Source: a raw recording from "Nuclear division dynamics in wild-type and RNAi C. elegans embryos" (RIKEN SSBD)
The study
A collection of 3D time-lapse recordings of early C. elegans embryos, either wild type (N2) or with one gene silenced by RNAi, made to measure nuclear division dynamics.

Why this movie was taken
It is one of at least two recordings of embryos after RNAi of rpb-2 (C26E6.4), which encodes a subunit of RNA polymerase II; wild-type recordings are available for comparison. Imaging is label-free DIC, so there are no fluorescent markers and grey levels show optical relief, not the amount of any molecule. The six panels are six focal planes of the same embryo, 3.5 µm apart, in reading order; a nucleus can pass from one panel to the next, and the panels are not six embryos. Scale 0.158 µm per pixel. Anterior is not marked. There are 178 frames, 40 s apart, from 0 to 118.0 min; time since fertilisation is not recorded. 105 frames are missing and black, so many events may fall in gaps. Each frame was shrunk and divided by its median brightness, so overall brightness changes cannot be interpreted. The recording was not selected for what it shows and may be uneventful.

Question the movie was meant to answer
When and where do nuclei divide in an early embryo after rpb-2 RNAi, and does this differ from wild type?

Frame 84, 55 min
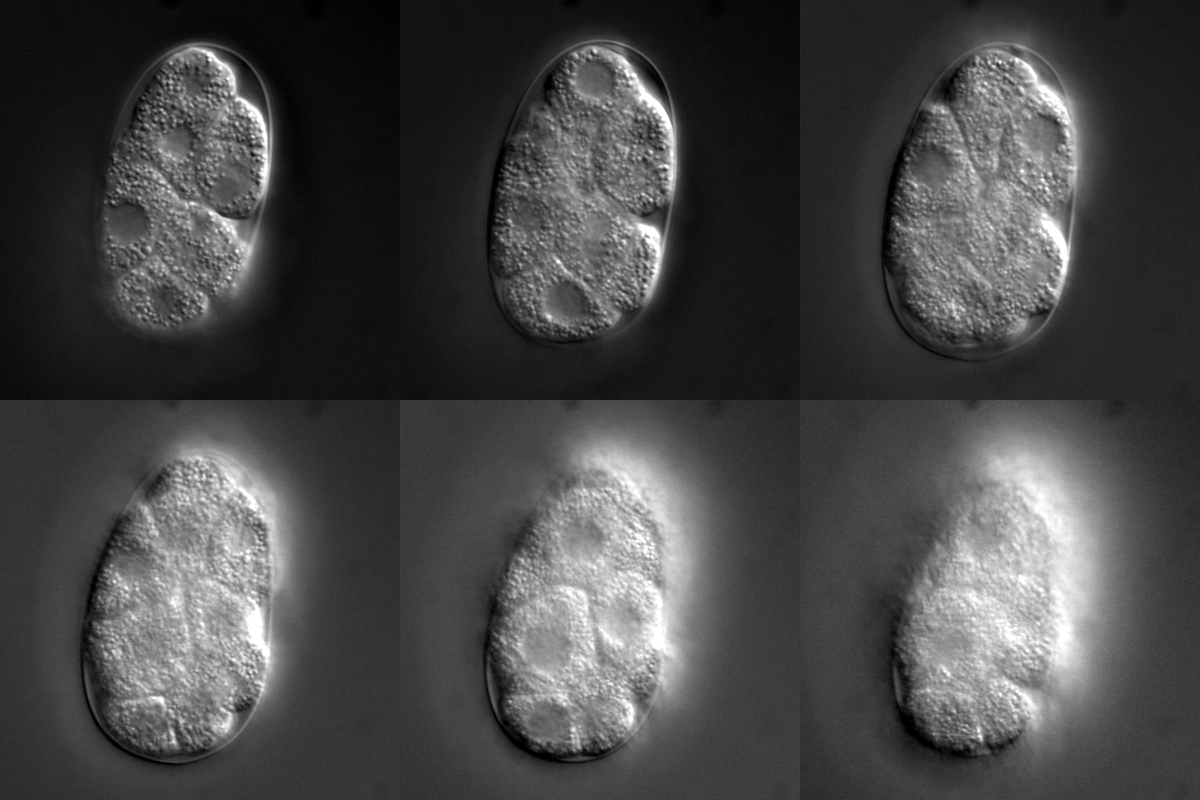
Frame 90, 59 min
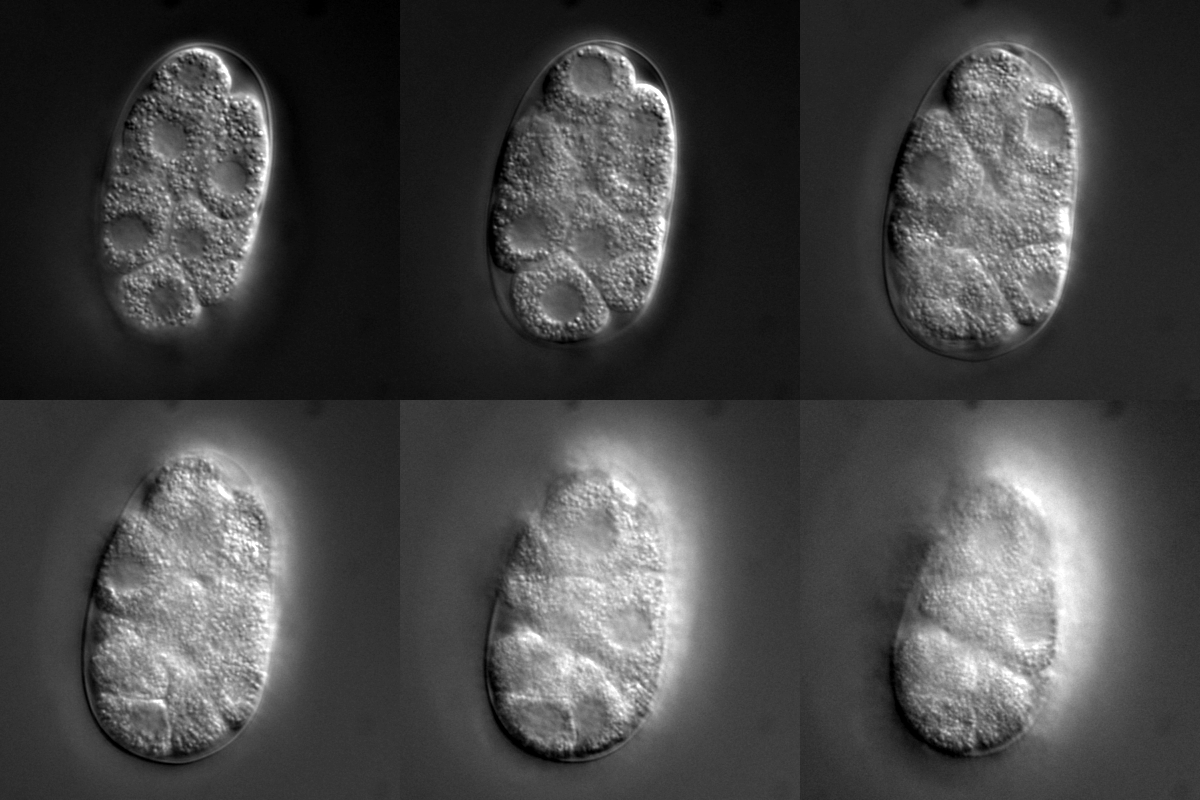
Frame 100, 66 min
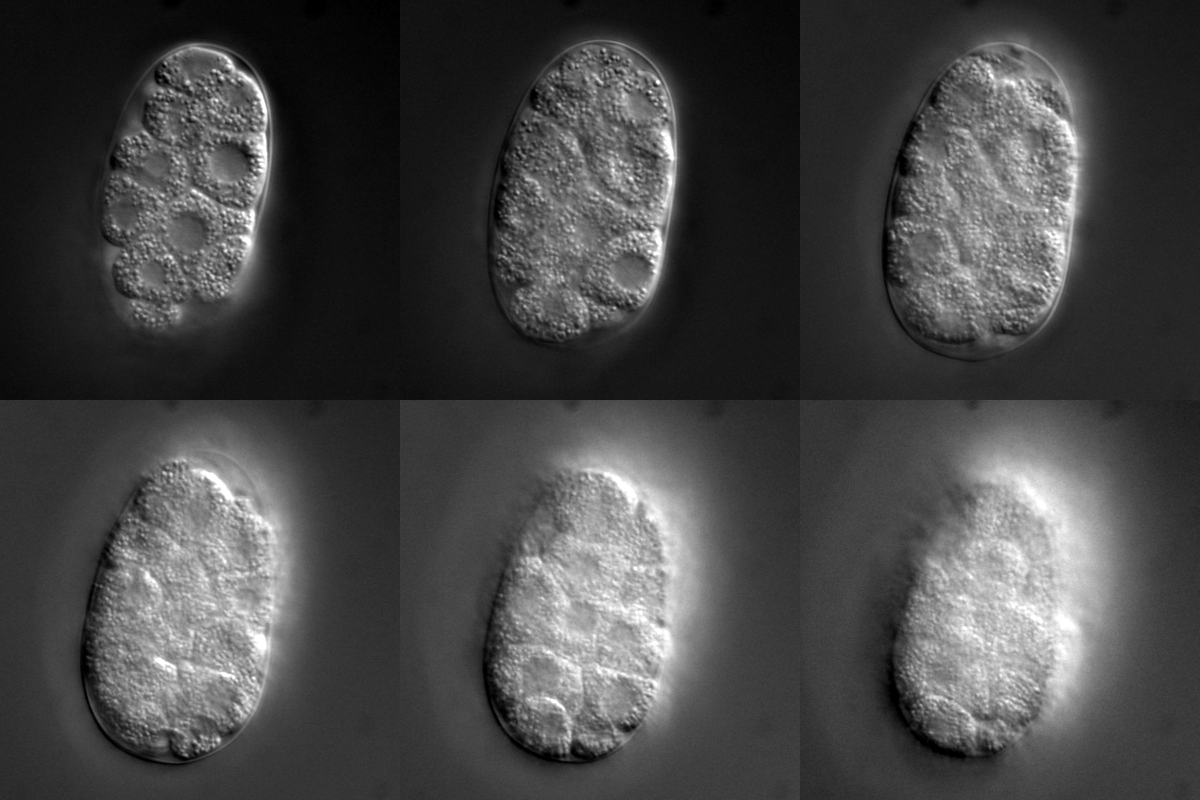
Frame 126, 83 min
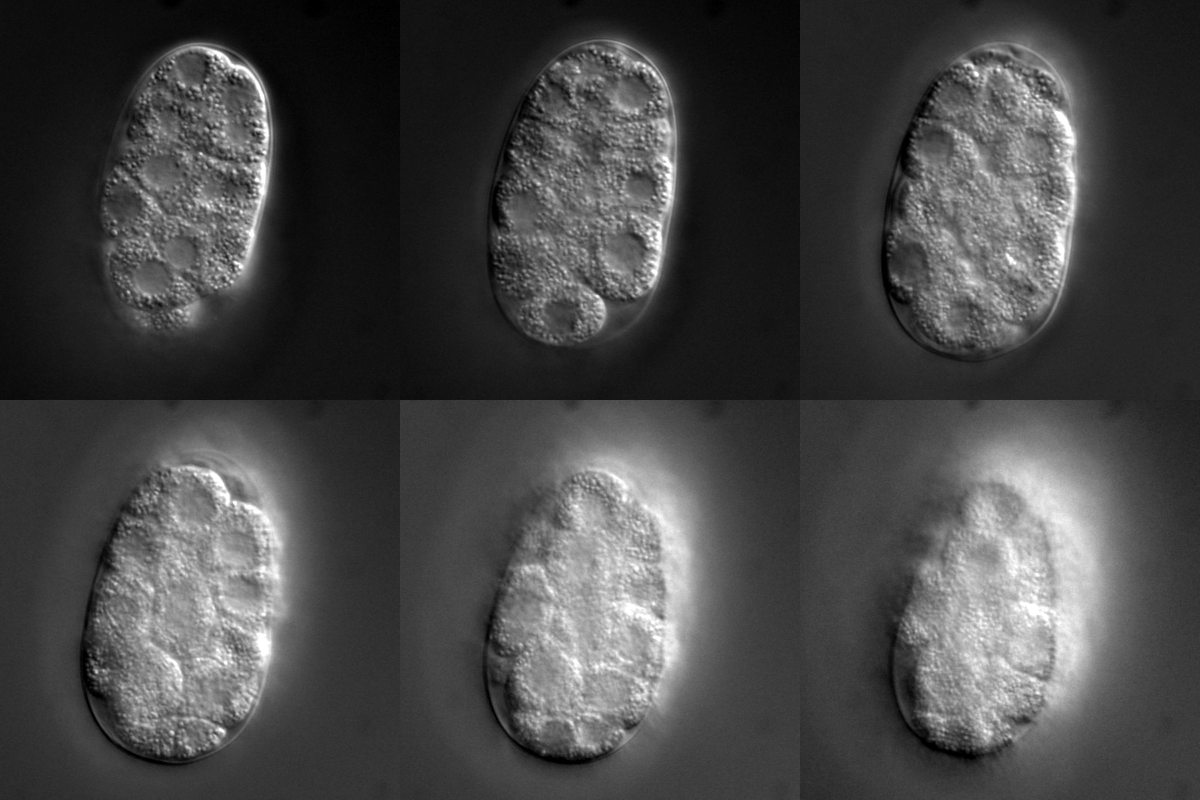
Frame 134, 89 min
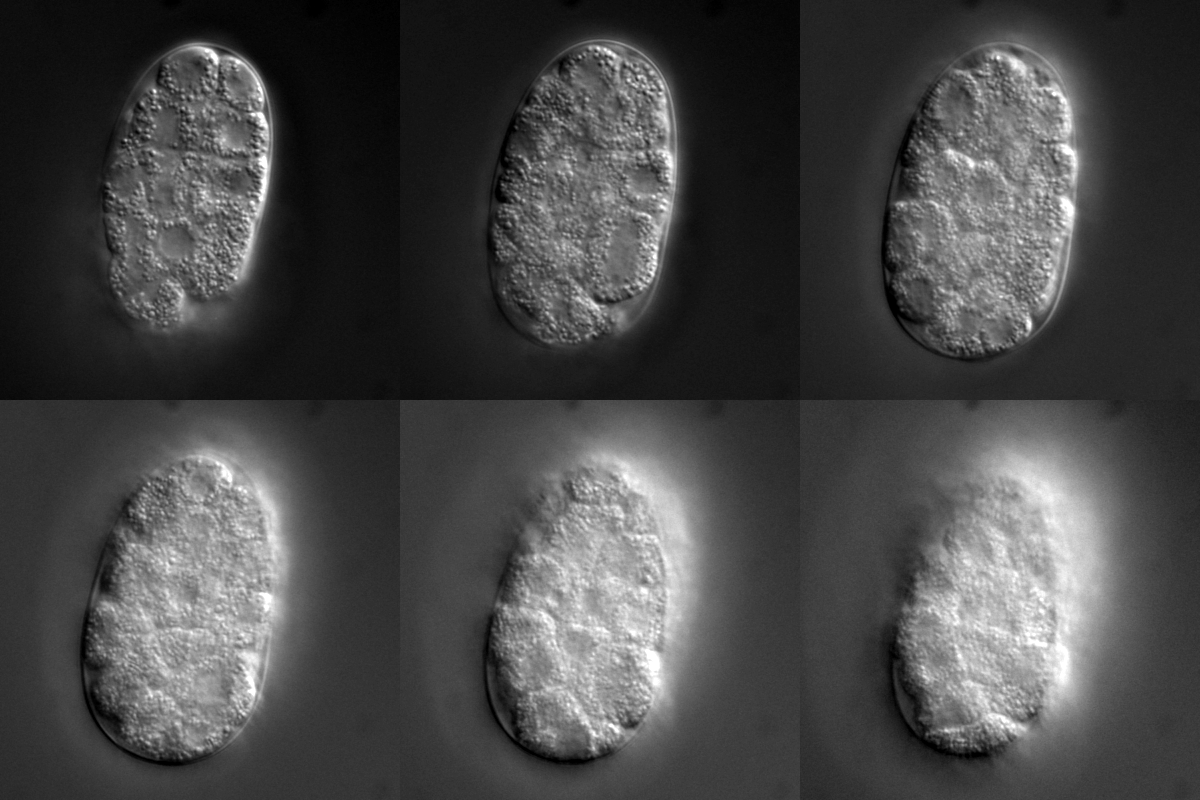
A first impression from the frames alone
E daughters enter mitosis early while the MS daughters keep normal time. Seen: E's nucleus was lost between 53 and 55 min. The probable Ea nucleus stayed round through 87 min, was an elongated lengthwise clear zone at 89 min, and two nuclei were present by 93 min. The cycle is therefore about 34 min, against 41-42 min in the wild-type recording cited in the notes and 42 min published [PMC4152275]. The gap behind the MS daughters is about 14 min instead of about 23. MS daughters took about 21 min against 20 min in wild type, so general slowing or speeding (for example temperature) cannot explain it. Inference: loss of zygotic transcription removes a mitotic brake only in the endoderm lineage, as published for wee-1.1. The direction is expected, but it directly answers the movie's question.

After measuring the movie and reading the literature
Gut precursor cell divides early after rpb-2 RNAi
In two of two worm embryos depleted of an RNA polymerase II subunit, one daughter of the gut founder cell divided after about 34 and 27 minutes, against 40-41 in two timed normal embryos, while neighbouring MS daughters kept normal time.

In wild-type C. elegans the E cell makes the whole intestine. Its daughters Ea and Ep wait about 40 min before dividing, roughly twice as long as the MS daughters, and move inside meanwhile. Does this survive loss of an RNA polymerase II subunit?

First, what could not be shown. Ep was not timed in the main movie, so the claim covers Ea, not both daughters. Knockdown, transcription, wee-1.1 and cell fate were not measured, and there is no control-RNAi movie.

I followed EMS from the four-cell stage to its division, then E to Ea. E's nucleus is present at 52.7 min and gone by 55.3-56.0. Ea keeps a round nucleus to 87.3 min, is a lengthwise clear zone at 88.7, cleaves at 90.0 and has given two nuclei by 93.3. A smoothness score falls at 90.0, though not yet at 88.7. The cycle is about 34 min (33-37). The MS daughters divide at about 76 min after 21-22 min, about 13 min before Ea.

In the second rpb-2 embryo, E divides at about 54 min, the MS daughters at about 75-76 and Ea at about 81: a cycle near 27 min and a gap of 5-6. So 2 of 2 rpb-2 embryos are early. Of four wild types opened, two were timed fully, at 40 and 41 min with gaps of about 20; neither was early. A third gave a tentative lower bound of about 40 min, and the fourth was not scored. Some wild-type E daughters were assigned by position and timing, and several tracks showed no usable dip. MS daughters kept time in both rpb-2 embryos, which argues against temperature. Missing frames allow about 2 min of error. No projection or averaging was used.

The inferred cause is a weakened zygotic endoderm programme. PMC4152275, the nearest paper opened, states that E daughters divide early and fail to start gastrulation when intestine is not made, and that WEE-1.1 in E lengthens this cycle. Loss of WEE-1.1 fits the main embryo (mutant 32 min, gap 10) but does not by itself explain 27 min in the second. Ea's shallow position and lengthwise division in the main movie agree with wider loss of E identity, but internalisation was not measured. 'Only in the endoderm lineage' was checked against MS daughters alone.

No source paper was found, and the record reports no result. This is an expected, internally controlled case of a known kind in two embryos. What is left as new is the rpb-2 case itself and the unexplained difference between the two embryos.

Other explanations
These are not all mutually exclusive.

1. Loss of WEE-1.1 alone (first reader's mechanism): about 20%. For: main movie (about 34 min, gap about 13) is near wee-1.1(ok418) (32 +/- 2 min, gap 10 +/- 1). Against: the second embryo (about 27 min, gap 5-6) is below that mutant, and wee-1.1 mutants gastrulate and are viable. Test needed: wee-1.1 reporter; not possible here.

2. Wrong cell: about 10%. For: more than half the rpb-2 frames are missing; the wild-type E daughters in 030304_01 and 030214_03 were assigned from position and timing, not followed frame by frame from E. Against: a trail from EMS to Ea in the main movie, the same region and order in the second, and published wild-type values of 40-42 min.

3. Temperature or general speed: under 5%. MS daughters keep wild-type timing in both rpb-2 embryos.

4. Missing frames: under 5%. They allow about +/-2 min, against differences of about 6 and 13 min.

5. Non-specific RNAi effect: about 5-10%. No control-RNAi movie.

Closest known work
Nearest opened: PMC4152275 (Robertson 2014; passages). Same: Ea/Ep cycle shortens from 42 to 32 min with MS daughters hardly changed (24 and 23 min), gap from 19 to 10 min; also states that E daughters divide early and fail to gastrulate when intestine is not made. Different: wee-1.1 and fate mutants, not polymerase depletion. Left as new: only that Ea is early after rpb-2 RNAi, in two embryos of different severity, one shorter than wee-1.1(ok418).

PMC4501849 (Ho 2015; passages opened). Same: cites END-3 loss and CDC-25.1 gain speeding E-lineage division; reports CBP-1 depletion turning E toward MS fate. Different: rpb-2 timing not found in the passages read; supplementary tables not seen.

PMC9641140 (opened, a check: searched terms did not match) and PMC3583717 (opened, a check: passages on internalisation) did not show this.

From memory, not opened: Powell-Coffman, Knight and Wood 1996 on ama-1 antisense blocking gastrulation, and Edgar 1994. These may already report early E-daughter division after polymerase loss.

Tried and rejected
Tracking Ep gave no clear trough in either rpb-2 embryo or in wild-type 030210_02, so no Ep cycle is claimed. The tracker jumps to a neighbouring nucleus after some divisions and misses one visible MS-daughter division in 030214_03; it was used only where the picture agreed. Late frames of 030214_03 and detailed frames of 030210_03 could not be viewed because the picture limit was reached.

Image artefacts: nothing was projected or averaged; the six panels are separate focal planes. Planes 3.5 µm apart can hide a nucleus that moves in depth, so neighbouring planes were searched. Median-brightness scaling changes grey level, not the presence of two nuclei. Missing frames limit timing to about +/-2 min.

